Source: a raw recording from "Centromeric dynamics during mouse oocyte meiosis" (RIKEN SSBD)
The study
A collection of confocal time-lapses of mouse oocytes in meiosis, on SUMO, PIAS ligases, Sgo2 and PP2A at centromeres, and on centromeric cohesion.

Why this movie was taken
It is one of several recordings of oocytes expressing mNeonGreen-PIAS1(dn), the dominant-negative C350S form of this SUMO ligase; others in the collection express mNeonGreen-CENP-C. That these serve as the comparison is likely but not stated. It was not chosen for what it shows and may be uneventful. Left: fluorescence, a maximum projection of 10 planes 2.7 µm apart, so depth is lost; green is the PIAS1(dn) fusion, magenta is H2B-mCherry (chromosomes). Right: transmitted light, middle plane only. The field is 30 µm (0.068 µm per pixel), so it may not hold the whole oocyte. 59 frames, about 15 min apart, from 0 to 872.7 min; the meiotic stage at time 0 is not recorded, and no treatment times are given. Jumps of the whole field are probably the microscope re-centring. Images are smoothed, gamma 0.8, with fixed contrast per channel, so a weak channel may show mostly background; bleaching is uncorrected.

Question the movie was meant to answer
In an oocyte expressing PIAS1(dn), where is the fusion over time, and how do the chromosomes behave during meiosis?

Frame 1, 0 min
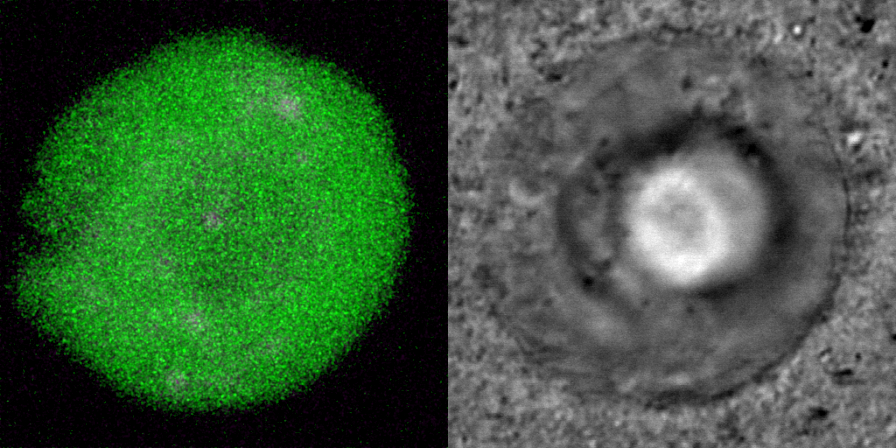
This is a fully grown-looking mouse oocyte still in prophase I arrest, with its nucleus, the germinal vesicle, intact. The sharply bounded sphere, about 26 µm across, is that nucleus rather than the whole cell: transmitted light shows a smooth nucleoplasm with a large, compact nucleolus inside, surrounded by granular cytoplasm that runs out of the field.

The PIAS1(dn) fusion is concentrated in the nucleoplasm and nearly undetectable in the cytoplasm at this contrast, so it has been imported and retained. It is diffuse, with no clear centromeric foci. PIAS1 normally helps the E2 enzyme Ubc9 pass SUMO to its targets; the C350S form presumably competes with the native ligase without supporting transfer.

H2B-mCherry marks only faint, scattered patches, some near the nuclear edge, as expected if the bivalents are still decondensed and weakly labelled beneath the strong fusion signal.

In mouse oocytes generally, rising Cdk1 activity dissolves the nucleolus and envelope, chromosomes condense, a spindle aligns the bivalents, and separase cleaves arm cohesin at anaphase I, while Sgo2–PP2A protects centromeric cohesin until meiosis II. The experiment asks where the fusion goes once the nucleus opens, and whether chromosomes condense, align and segregate normally when SUMO ligation is disturbed.

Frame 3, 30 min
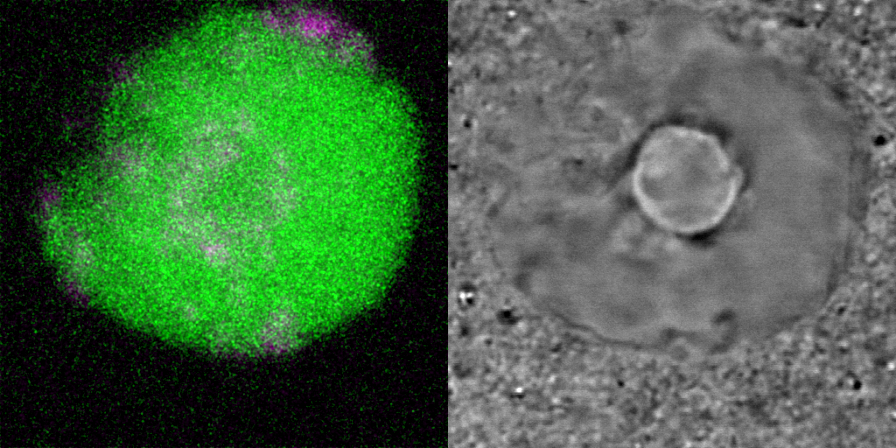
The oocyte is leaving prophase arrest, and germinal vesicle breakdown is probably starting. At 15 min the nucleus was still sharply outlined around a smooth nucleolus about 11 µm across. By 30 min the nucleolus measures about 7 µm and the nuclear border is irregular and partly blurred. Rising Cdk1 activity, which disassembles nucleoli and loosens pores and lamina in mouse oocytes, would explain both, although a shift in focal plane could account for some of the nucleolar shrinkage.

Most PIAS1(dn) remains in the nucleoplasm, where it looks brighter than at 0 min. A faint signal now appears in the cytoplasm, and the fusion is weaker on the side with the blurred border, suggesting leakage through an opening envelope rather than complete dispersal.

H2B-mCherry now marks distinct masses at the nuclear edge and around the nucleolus, so the chromosomes are probably condensing, though weaker masking by the fusion at the edge may help. PIAS1(dn) still shows no centromeric foci.

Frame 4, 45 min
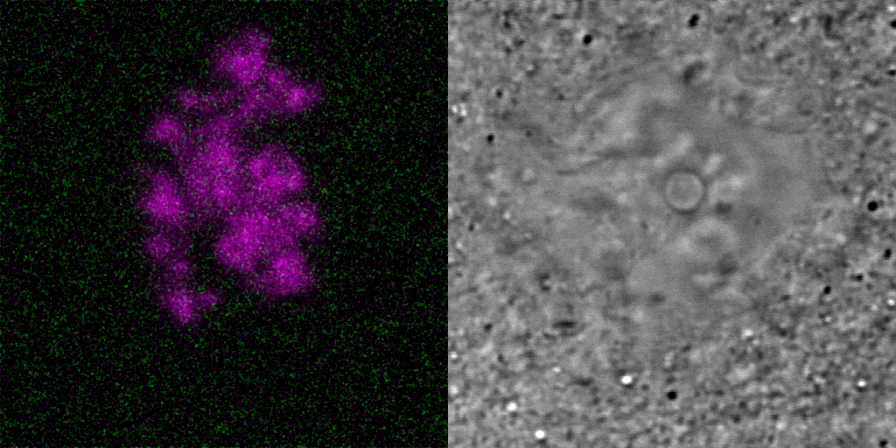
Germinal vesicle breakdown is now clear: the nuclear border can no longer be made out in the imaged plane, leaving an irregular, organelle-poor zone that granular cytoplasm is starting to invade. The nucleolus has dwindled to about 3 µm, which makes progressive disassembly a better explanation than focal drift for its earlier shrinkage.

PIAS1(dn) has lost its nuclear enrichment within one 15 min interval, leaving a weak, nearly uniform signal. That signal is more than tenfold below the nuclear level but clearly above what the cytoplasm showed before breakdown, so the fusion has spread into the cytoplasm. Mixing into the much larger oocyte volume is enough to explain the fall, although some degradation cannot be excluded. Most of the fusion was therefore soluble or only loosely bound, and none is visibly enriched on chromosomes or centromeres at this contrast.

H2B-mCherry shows the chromosomes as crowded masses in a cluster about 12 by 20 µm. Those at the former nuclear edge have drawn inward, probably through early microtubule or actin forces. Condensation is likely continuing, but loss of the overlying fusion signal also makes the chromosomes easier to see.

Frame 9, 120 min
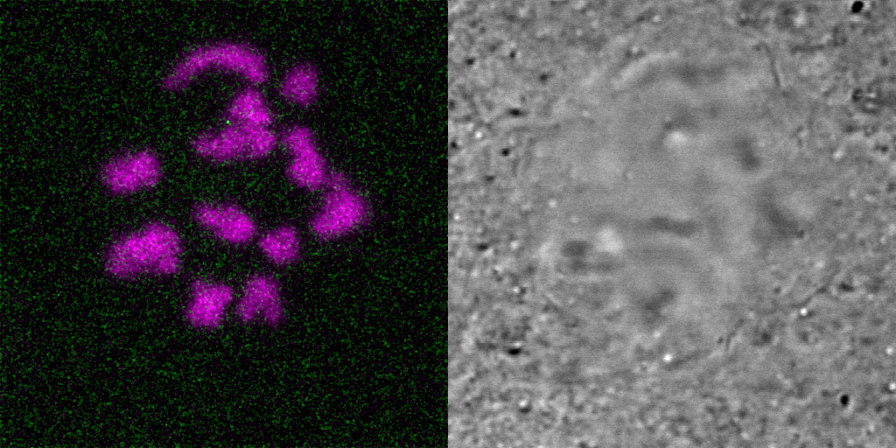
The oocyte has moved into prometaphase I: its chromosomes have condensed into separate bodies and spread outward. The crowded cluster loosened from about 60 min, and by 120 min H2B-mCherry shows roughly a dozen compact masses, some bent or arched, across about 18 by 19 µm. Mouse oocytes have 20 bivalents, so some probably overlap in projection or lie outside the stack. In other mouse oocytes, microtubules growing around chromatin form a ball and push bivalents to its surface; that would explain this dispersal, though no microtubules are labelled. No metaphase plate has formed.

The nucleolar remnant was last clear at 60 min, so its disassembly appears complete. The organelle-poor zone rounded up, with a thin, wavy boundary at 75–105 min that has since faded. Membrane remnants or surrounding ER probably persisted there, although the envelope was already permeable.

PIAS1(dn) stays weak and diffuse, no brighter over the chromosomes than around them and without centromeric foci. Condensation and individualisation thus proceed despite its expression.

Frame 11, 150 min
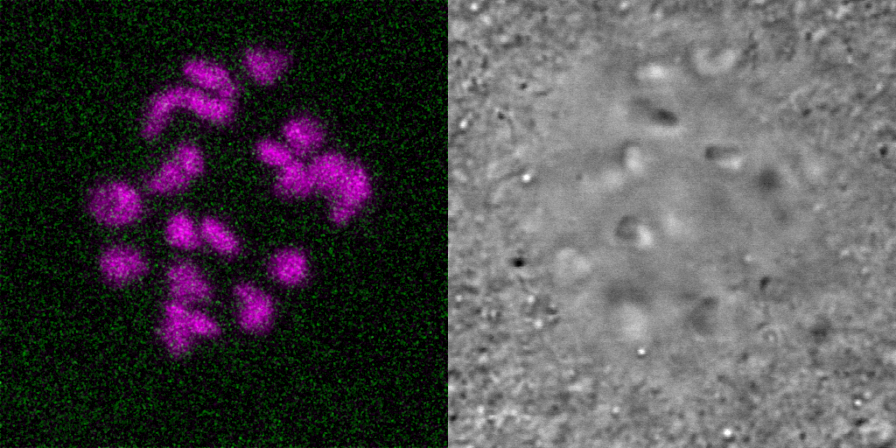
The oocyte remains in early-to-mid prometaphase I, with its chromosomes still dispersed and being rearranged rather than aligned. H2B-mCherry now resolves about 16 or 17 masses, close to the expected 20 bivalents, spread over roughly 19 by 21 µm, slightly wider than at 120 min. Their relative positions changed at both 15 min steps, so they are moving individually, too far between frames to track each one. Some of the higher count may only reflect less overlap in projection.

Many masses lie toward the periphery with a few near the middle, which fits bivalents on the surface of a microtubule ball, although projection cannot prove this. Kinetochores probably lack stable end-on attachments at this stage, as in other mouse oocytes. Bivalents are individually visible in transmitted light within a zone that still excludes granules, consistent with a growing spindle, but its outline is too diffuse to show poles.

PIAS1(dn) stays diffuse and weak, slightly stronger than at breakdown, without centromeric foci.

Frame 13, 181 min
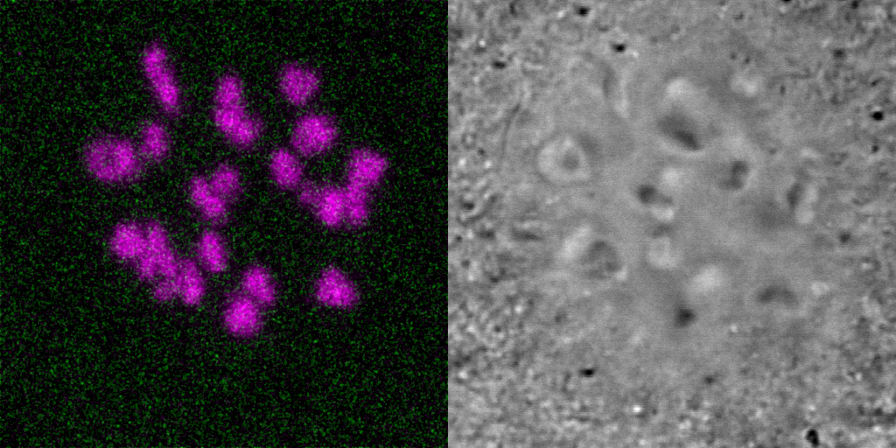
The oocyte remains in prometaphase I, with its bivalents still being repositioned individually and no metaphase plate forming. H2B-mCherry shows roughly 18 masses over about 20 by 20 µm, so outward spreading has nearly levelled off while rearrangement continues. At 166 min most chromosomes lay in a loose ring around a sparse centre, but by 181 min several again project near the middle. That ring could be an early prometaphase belt, which forms around the future spindle equator in other mouse oocytes (PMC12457643), or simply a passing view of a chromosome-covered microtubule ball. Its loss argues against stable alignment.

One large mass at the chromosome periphery appears as a ring around a darker centre in transmitted light, perhaps a bivalent joined by two chiasmata and seen face-on, although focus can create similar halos. An elongated mass nearby may be a stretched bivalent or two overlapping ones.

PIAS1(dn) stays diffuse and weak, with no centromeric foci, and no spindle poles are discernible.

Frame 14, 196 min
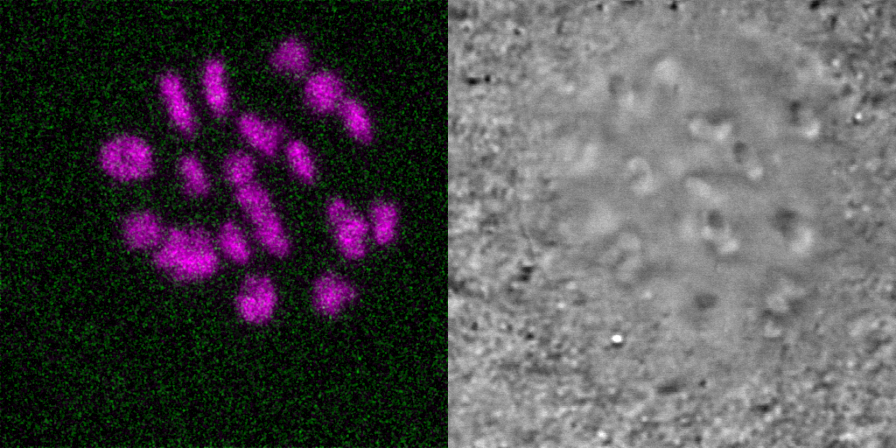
The bivalents are becoming oriented together, which suggests that the microtubule ball is acquiring a bipolar axis, although they have not yet congressed. H2B-mCherry shows about 18 masses over the same roughly 20 by 20 µm, but they are better separated than at 181 min. At least eight elongated ones now have nearly parallel long axes, where before their orientations were mixed. The rounder masses may be bivalents seen end-on, tilted or overlapping.

Shared orientation without a plate fits kinetochores beginning to be pulled toward opposite sides. In other mouse oocytes, a spherical spindle elongates between prometaphase, about 2 h after envelope breakdown, and metaphase, by about 5 h, and stretches the bivalents along its axis (PMC12457643); this oocyte is about 2.5 h past breakdown. Early stretching is likely to come from unstable or lateral attachments. Neither microtubules nor centromeres are labelled, and a passing coincidence of orientations remains possible.

PIAS1(dn) stays diffuse and weak, without foci, so its expression has not visibly prevented this ordering.

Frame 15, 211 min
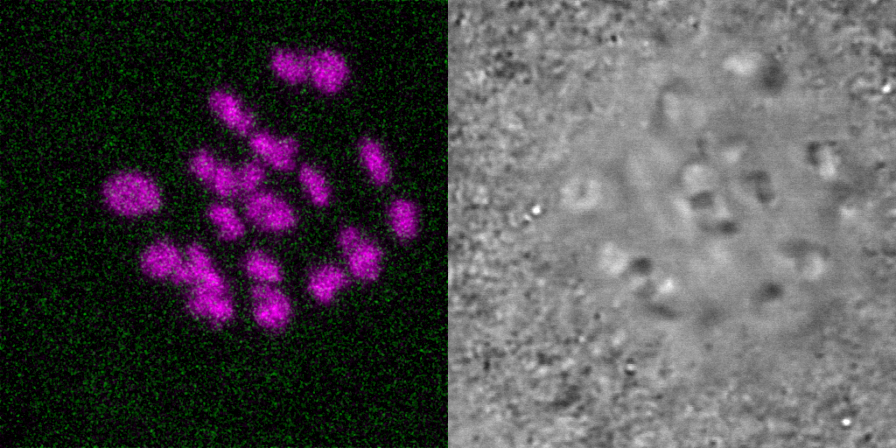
The oocyte stays in prometaphase I, but its bivalents have kept their common orientation. This makes a developing bipolar axis more likely and chance alignment less so. At least eight elongated H2B-mCherry masses still lean the same way at 211 min, even though several have changed position relative to their neighbours, so the order seems to survive individual movement. Opposing pulls on homologous kinetochores would do this, probably through attachments that are still turning over.

Congression has not begun visibly: bivalents remain scattered by roughly 13 µm along that shared axis, within an overall spread of about 20 µm. The long central body is now shorter and broader, so it was either tilted or two overlapping bivalents, not necessarily one under strong stretch. The rounded peripheral bivalent keeps a ring-like outline in transmitted light, consistent with a ring bivalent seen face-on.

PIAS1(dn) remains weak and diffuse without foci, and the granule-poor zone shows no discernible poles.

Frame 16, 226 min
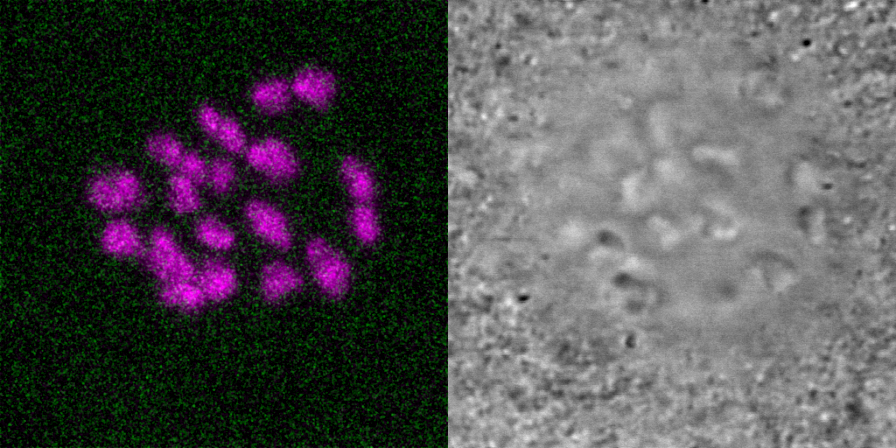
The oocyte remains in prometaphase I, about 3 h after envelope breakdown: its bivalents keep their common orientation and are drawn slightly closer together, but they do not form a plate. About 19 H2B-mCherry masses now occupy roughly 20 by 16.5 µm, down from about 21 by 19 µm. Most of that change could be rotation or tilt of the group, because scatter along the shared axis has barely fallen, staying near 13 µm.

At least seven elongated bivalents still lean alike, and one near the edge now shows two lobes with a narrow waist. That shape fits homologs under opposing pull while chiasmata and arm cohesin hold them together, although two touching bivalents could look similar. Persistent order without congression suggests a bipolar axis whose kinetochore attachments are still turning over.

The peripheral bivalent has lost its ring-like outline in the single transmitted-light plane, so the ring reading was focus-dependent and remains unproven. PIAS1(dn) stays diffuse and weak, without foci.

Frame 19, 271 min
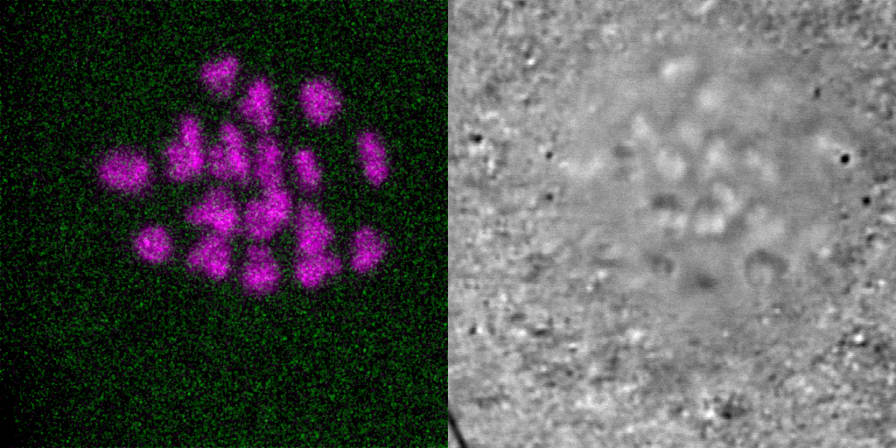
The oocyte is still in prometaphase I, about 3.8 h after envelope breakdown. Its bivalents share a rough orientation, but that common axis is turning and no plate is forming. Most elongated H2B-mCherry masses leaned the same oblique way through 256 min, and by 271 min many had swung together by roughly 20–30°. Collective turning fits a bipolar spindle, or the whole oocyte, rotating with its chromosomes.

Bivalents still shift individually. One stood apart from the group at 256 min, but none is similarly isolated on that side at 271 min. Their centres remain scattered over about 13 µm along the new axis, so congression is not evident. Attachments are probably still being exchanged. Several masses now look tapered or lobed, which could reflect pulling on homologs, though overlap or tilt is equally plausible. Plate formation takes hours in other mouse oocytes, about 4 h in meiosis I (PMC6680117), so this alone does not show that PIAS1(dn) causes a delay.

The diffuse cytoplasmic signal has about doubled since breakdown and clearly exceeds the medium outside the oocyte, probably because the fusion is still being translated. It shows no chromosomal foci.

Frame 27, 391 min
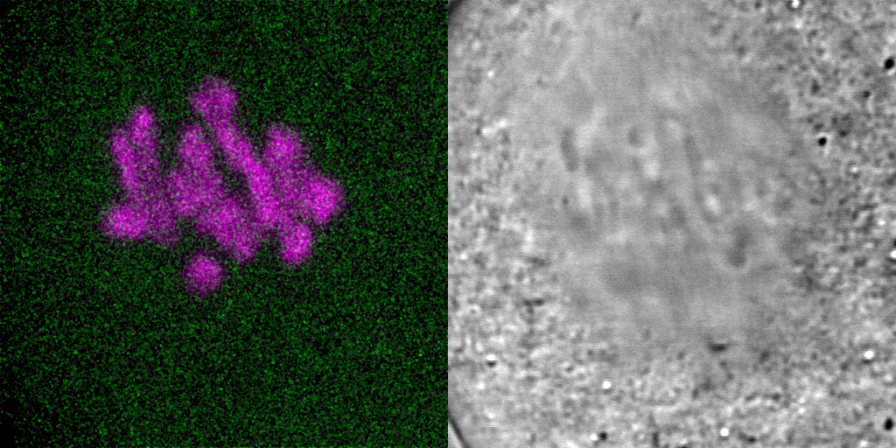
The oocyte has entered late prometaphase I, about 5.8 h after envelope breakdown: its bivalents are being stretched along a common axis but still have no tight plate. Most were compact at 286 min, about 3–4 µm long. By 301–316 min several were drawn out along that axis, and at 391 min one slender body runs for at least 7 µm. Opposing kinetochore pulls on homologs held by arm cohesin would explain this, although end-to-end overlap in projection may lengthen some. The organelle-poor zone is now elongated and faintly striated along the same axis, strengthening the case for a bipolar spindle.

The cluster narrowed from about 19 to 16 µm across, yet chromosomes remain scattered by about 12 µm along the axis, with rounded masses at both ends. These could be unaligned bivalents or, less likely, prematurely separated homologs. Blur and overlap prevent a count. In this oocyte alone, slow congression cannot be attributed to PIAS1(dn).

The fusion stays diffuse, without foci, but its cytoplasmic signal has kept rising and is now about threefold its level just after breakdown, probably through continued translation.

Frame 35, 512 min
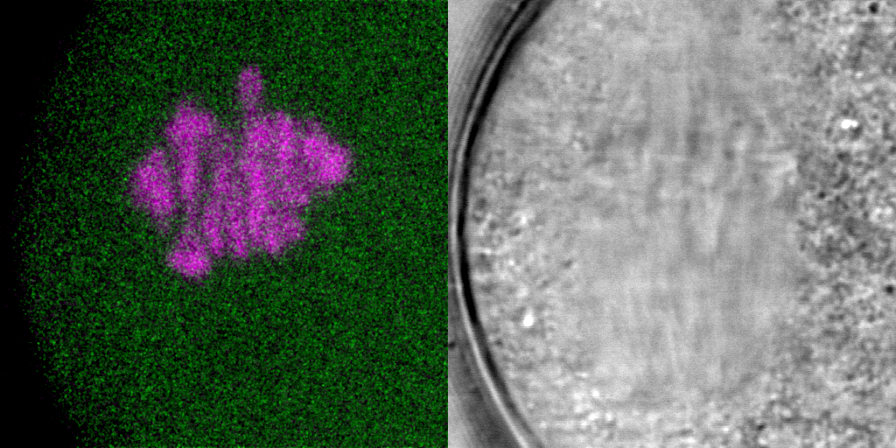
The oocyte has built a long bipolar spindle and gathered its bivalents into a loose metaphase-I-like plate, but the plate does not stay compact. The striated zone now runs about the length of the field, roughly parallel to the nearby cortex. The chromosomes narrowed from about 15 µm along its axis to about 10.5–11 µm by 421–436 min, stayed mostly near 11–12 µm until 481 min, then respread to about 14.5 µm by 512 min, 7.8 h after envelope breakdown. A slender thread linked the isolated mass to the group at 406 min, suggesting a stretched bivalent rather than a free homolog.

Thin bodies up to about 9–12 µm long now protrude along the axis. Strong kinetochore pulling on homologs held by chiasmata would explain them; early anaphase I, with cohesin being cleaved, is possible, but no gap separates two groups. A CENP-C oocyte of the same collection divided from a plate about 10 µm wide with rods of up to about 8 µm, so a loose plate is not by itself a sign of PIAS1(dn).

The diffuse cytoplasmic signal is stronger than at 391 min and still shows no chromosomal foci. Other PIAS1(dn) oocytes brighten in the same way and the CENP-C ones do not, which favours continued translation over autofluorescence, although contrast differs between recordings.

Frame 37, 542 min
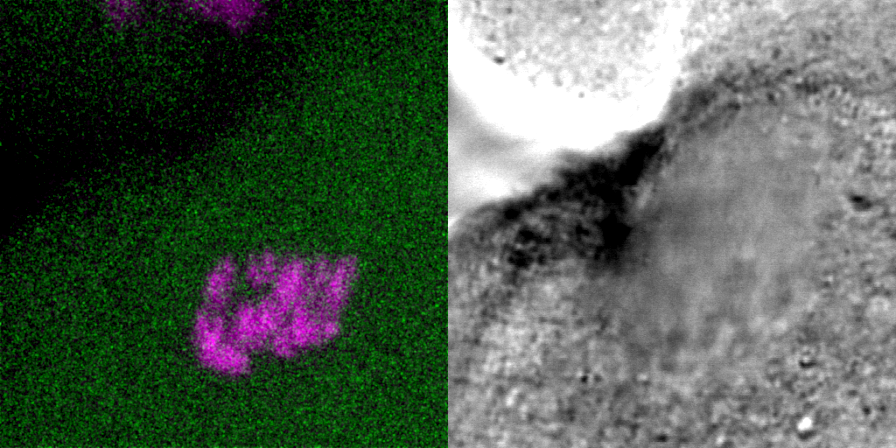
The oocyte has gone through anaphase I and is extruding its first polar body, all within about 30 min. At 527 min the H2B-mCherry masses lengthened to about 17 µm along the spindle axis and opened gaps, though some still bridged the middle. By 542 min two sets lie roughly 20 µm apart: one in the oocyte, and one, cut off by the field, in a rounded body behind a deep cleft. The respreading at 512 min therefore probably led into anaphase rather than plate failure.

Separase has presumably cleaved arm cohesin, freeing homologs, while actomyosin furrows the cortex around the spindle. The retained chromosomes are near-parallel rods in a block of about 11 by 8.5 µm, as expected for dyads trailing their arms. Even division cannot be checked.

Onset about 8 h after envelope breakdown is ordinary for mouse oocytes, so PIAS1(dn) has not blocked meiosis I. It remains diffuse, without chromosomal foci.

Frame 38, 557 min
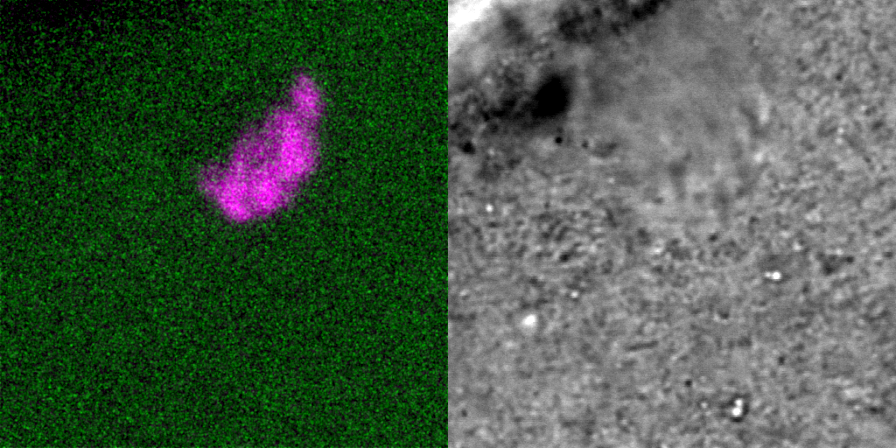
The oocyte has passed into late anaphase or telophase I, and its retained chromosomes are gathering into one compact mass. The near-parallel rods of 542 min, in a block of about 11 by 8.5 µm, have merged in H2B-mCherry into a denser, slightly curved band about 11 by 5–6 µm, in which single dyads can no longer be resolved. Shortening of trailing arms, poleward pulling and chromosome clustering as Cdk1 activity falls probably all contribute, although a tilt of the set could account for some of the narrowing. In other mouse oocytes this clumping is brief and no nucleus re-forms, because Cdk1 rises again for meiosis II.

A granule-poor zone still lies between these chromosomes and the dark cleft tip, consistent with a persisting spindle midzone. The re-centred field has lost the polar-body set, so completion of cytokinesis cannot be judged. No lagging chromosome is visible on the retained side, and PIAS1(dn) remains diffuse, without enrichment on the compacted chromatin.

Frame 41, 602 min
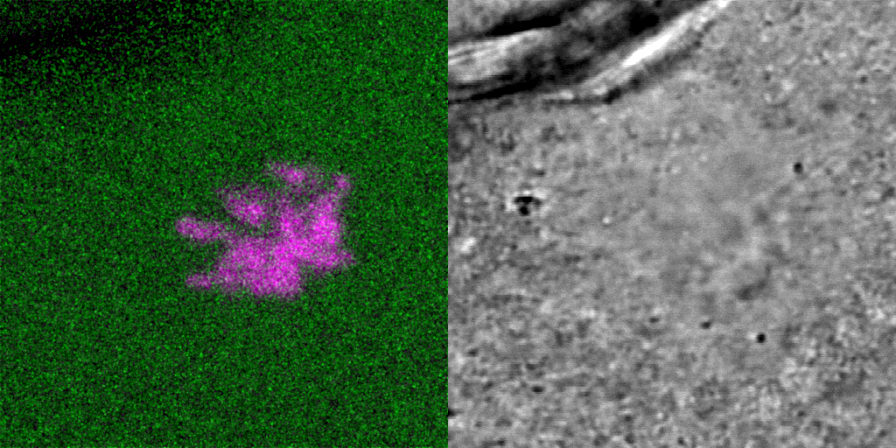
The oocyte is probably entering prometaphase II: its retained dyads stay clumped for about 45 min after anaphase, then loosen within one 15 min interval. H2B-mCherry shows a compact mass through 587 min, whose changing width between 557 and 587 min is probably tilt. By 602 min it has spread to about 12 by 9 µm, with separate bodies projecting mainly toward the nearby cortex. Cdk1 reactivation and growth of a second spindle around the chromatin would explain this dispersal, though neither is labelled.

No nucleus has re-formed. PIAS1(dn), which was concentrated in the germinal vesicle, stays diffuse and does not gather around the chromatin at any step, as expected when mouse oocytes go directly from meiosis I to II.

The granule-poor midzone fades after 572 min, leaving a vaguer clear zone around the chromosomes, while the oocyte border becomes smooth where the dark cleft was. That fits the first spindle disassembling and cytokinesis finishing, although re-centring leaves the polar body unconfirmed.

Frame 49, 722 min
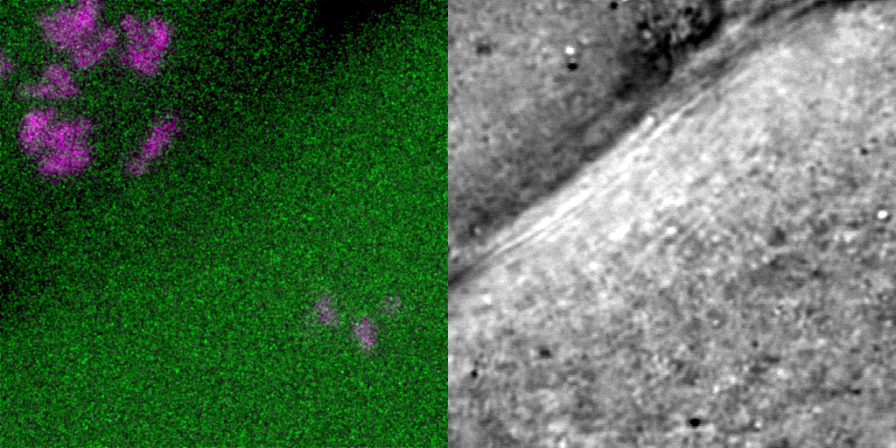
The oocyte is in prometaphase II. Its dyads stretched into a band about 15 µm long, parallel to the cortex, at 617 min, with one apart, then appeared as about 16 separate bodies across roughly 12 µm at 647 min. A second microtubule array probably spreads them, although the band could also be a disc of chromosomes that then turned face-on. No metaphase II plate is evident.

Only three faint H2B-mCherry masses remain in the oocyte at 722 min, but this is not chromosome loss: they also faded at 662 min, and roughly ten were back at 677 and again at 707 min, so most have probably moved outside the imaged depth.

The first polar body is confirmed from 647 min, when its own chromosomes and rounded edge are in view and a persistent membrane boundary divides it from the oocyte, which supports completed cytokinesis. Its chromosomes also separate into distinct bodies, then look clumpier at 722 min, perhaps by overlap; neither set visibly re-forms a nucleus. PIAS1(dn) stays diffuse and gathers on neither set. It appears weaker in the polar body, perhaps only because less of that smaller cell lies within the imaged depth.

